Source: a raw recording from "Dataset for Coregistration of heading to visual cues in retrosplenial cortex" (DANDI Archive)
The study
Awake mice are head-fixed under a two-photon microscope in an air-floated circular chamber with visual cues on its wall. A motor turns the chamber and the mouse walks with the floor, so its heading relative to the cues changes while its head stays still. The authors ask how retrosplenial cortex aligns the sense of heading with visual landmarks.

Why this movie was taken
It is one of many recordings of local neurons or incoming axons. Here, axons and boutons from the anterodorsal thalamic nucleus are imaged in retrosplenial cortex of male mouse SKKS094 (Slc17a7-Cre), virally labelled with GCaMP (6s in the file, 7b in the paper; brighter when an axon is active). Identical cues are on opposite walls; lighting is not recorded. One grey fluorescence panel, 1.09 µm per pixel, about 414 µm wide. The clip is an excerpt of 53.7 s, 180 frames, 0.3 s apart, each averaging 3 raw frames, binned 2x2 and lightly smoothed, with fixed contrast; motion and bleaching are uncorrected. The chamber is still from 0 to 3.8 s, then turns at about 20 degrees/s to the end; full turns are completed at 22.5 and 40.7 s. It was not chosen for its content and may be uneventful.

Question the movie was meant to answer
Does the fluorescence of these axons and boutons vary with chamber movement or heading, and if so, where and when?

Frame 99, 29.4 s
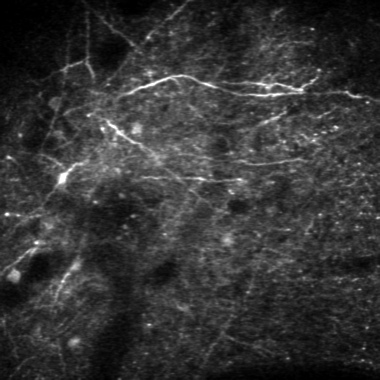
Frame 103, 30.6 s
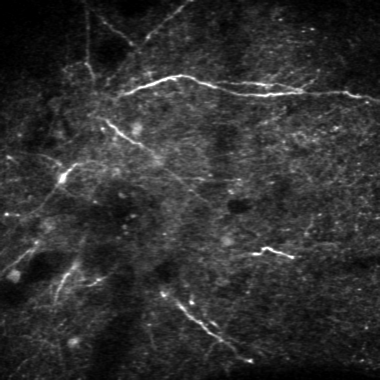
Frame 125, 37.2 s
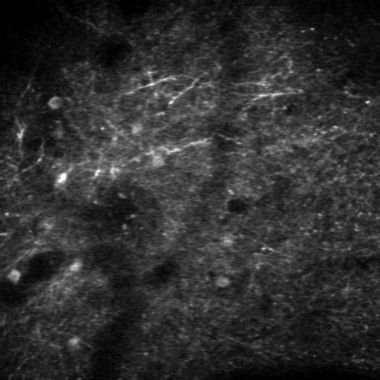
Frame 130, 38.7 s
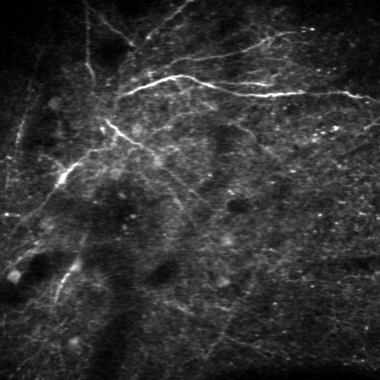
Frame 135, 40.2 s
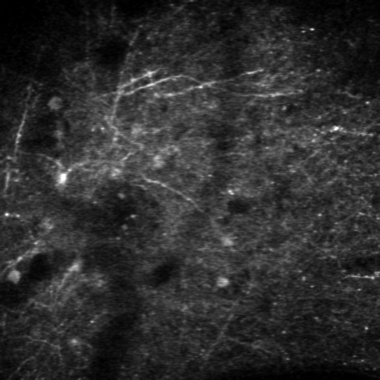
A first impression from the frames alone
The forked ensemble's branches point back to one small region, as in a single apical tuft with all-or-part calcium events. Seen: at 29.4, 35.1 and 38.7 s the same smooth, thick, forking processes light together. The trunk, the diagonal and the edge branches all point back toward one small area where no soma is in focus. Known: pyramidal apical dendrites spread tangentially like this in layer 1 and can fire tuft-wide or branch-restricted calcium spikes. Inference: much of this 'ensemble' could be one cell's tuft rising from below. The partial event at 41.7 s would then be branch-restricted dendritic activity, not proof of several neurons as note 14 argued. If so, a recording meant for thalamic axons also holds dendritic spikes in their cortical target layer.

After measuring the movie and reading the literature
A dendrite tuft lights up among thalamic axons
In a recording meant to show incoming thalamic axons, twelve of twelve measured branch segments spread around one small area brighten together in three of three large events, which looks more like the top dendrites of a local cortical neuron than like thalamic axons.

What cannot be tested here comes first. One optical plane does not show whether the branches join below, which cell owns them, or why a cortical cell would carry the indicator. The dendrite reading is therefore inference from shape and timing.

The ensemble itself is real. Correlating every pixel with the trunk draws a star of branches crossing most of the field, and a seed on the diagonal draws the same star. Twelve of twelve segments rise in three of three large events, at 29.4, 34.8-35.1 and 38.4-38.7 s. Their median correlation is 0.91, against 0.16 and 0.24 for bright processes elsewhere. Motion is about a pixel at most. 'Together' means within 0.3 s, since each frame averages three raw ones. The proximal segments aim at an area near px (109,112) with a 15 µm miss: p = 0.007 to 0.015 for six or seven lines, about 0.1 for fewer. Trunk, diagonal and vertical edge branch are smoother than beaded processes nearby; one edge branch is not.

Several measurements go against one perfectly shared signal. Relative branch amplitudes change between events (p = 4e-6 and 3e-7), and the first-frame fraction varies over branches in two events. Overlap with other processes, clipping and scan timing could do this, and so could a second cell. I give about 70% to a single cell.

The reader's branch-restricted event at 41.7 s is not supported. It fits a 14% copy of the whole arbor, with nine of twelve segments detected and one, F, too strong where another process overlaps. That agrees with layer 5 tufts in visual cortex, where branches correlate at 0.92 and branch-only events are rare (PMC6974354).

A thalamic head-direction axon is less likely. The large events start at three different headings, and the trunk stays quiet at the four other passes of those headings, though 2.7 laps is little.

Similar thick branching processes are clear by eye in three of four other ADN-axon movies, all from one other mouse, and not in a soma movie. An automatic count of multi-part ensembles passes three of four too, but fails movie 81, and cannot tell dendrites from axons.

The paper passages read treat these signals as ADN axon terminals and mention no dendrites. Text and record disagree on genotype and construct. Its rule of keeping one of any ROIs correlated above 0.5, and its manual checks, would limit any effect; nothing here shows that its conclusions change. What is new is only the place: tuft-like events in a recording deposited as thalamic axons.

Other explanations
1) Branches of one widely spreading thalamic axon: about 12%. For: target of the injection; fields also hold beaded axons; E3 is nearly as uneven as those. Against: smooth, thick, forked trunk radiating from one area. Also, large events start at headings 134, -118 and -48, and at the 4 other passes of those headings the trunk changes by at most 1.7 units against 17-42, unlike a head-direction axon. With 2.7 laps this is weak, and remapping or drift is not excluded.
2) Two or more cells firing together: about 30% for at least some branches, mainly F, G and the edge V. For: no joint visible; amplitude ratios and onset fractions differ between branches; dim branch N1 has ratio 0.67 in the weak event. Against: 12 of 12 segments in 3 of 3 events, rank-1 energy 97-99%. The ratio differences also have ordinary causes: overlapping processes, gamma and 8-bit clipping, indicator nonlinearity, raster timing; these were not separated.
3) Layer 1 interneuron or other local dendrites: about 5%; no soma at the root.
4) Motion, focus, averaging or display artefact as the source of the star: under 1%. Controls fall or stay flat in the same frames.
5) Branch-restricted dendritic event at 41.7 s: about 10%.

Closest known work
Nearest, opened: PMC6974354 (passages): V1 layer 5 tufts, awake mice, sibling branches r = 0.92, rare branch-specific events limited to smallest amplitudes. Same: global tuft events. Differs: known labelled cells, area V1. What is left as new is only the place: such a tuft-like arbor inside a recording deposited as thalamic axons in retrosplenial cortex.
PMC11677229 (passages): barrel cortex tufts segmented by correlation, single-plane 433 µm field; warns that one plane can merge or split tufts, which applies here.
PMC8233040 (passages): anterior thalamic axons in granular RSC layer 1a overlap apical dendrites of low-rheobase cells; slices, no in vivo dendritic imaging.
PMC7001879: abstract only, tuft-wide events in barrel cortex.
Voigts and Harnett 2020, RSC dendrites: seen only as reference 66; not found by search, not opened.

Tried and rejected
Branch-restricted event at 41.7 s: not supported. Fixed amplitude ratios between events: rejected, p = 4e-6 and 3e-7. Identical onset fractions over branches: rejected in 2 of 3 events; all start within the same 0.3 s frame, and no root-to-tip order was read from it because averaging and raster scan confound it. Exact point convergence: not established. Trunk taper: not found. Extent of correlated pixels in other movies: not discriminating, soma movie as large; replaced by the elongated-part count, which 81 fails. Literature for how virus in ADN labels RSC pyramids, or Emx1-Cre in thalamus: nothing decisive.
Excerpting and processing: this is a single optical plane, not a projection, and seed maps summarise time but the star is visible in single frames. Averaging 3 raw frames and 0.3 s sampling could hide delays, so 'together' means within 0.3 s. Binning and smoothing could hide spines or boutons. The 53.7 s excerpt limits events to three plus one. The fit of one line to the merged process used hand-set values.

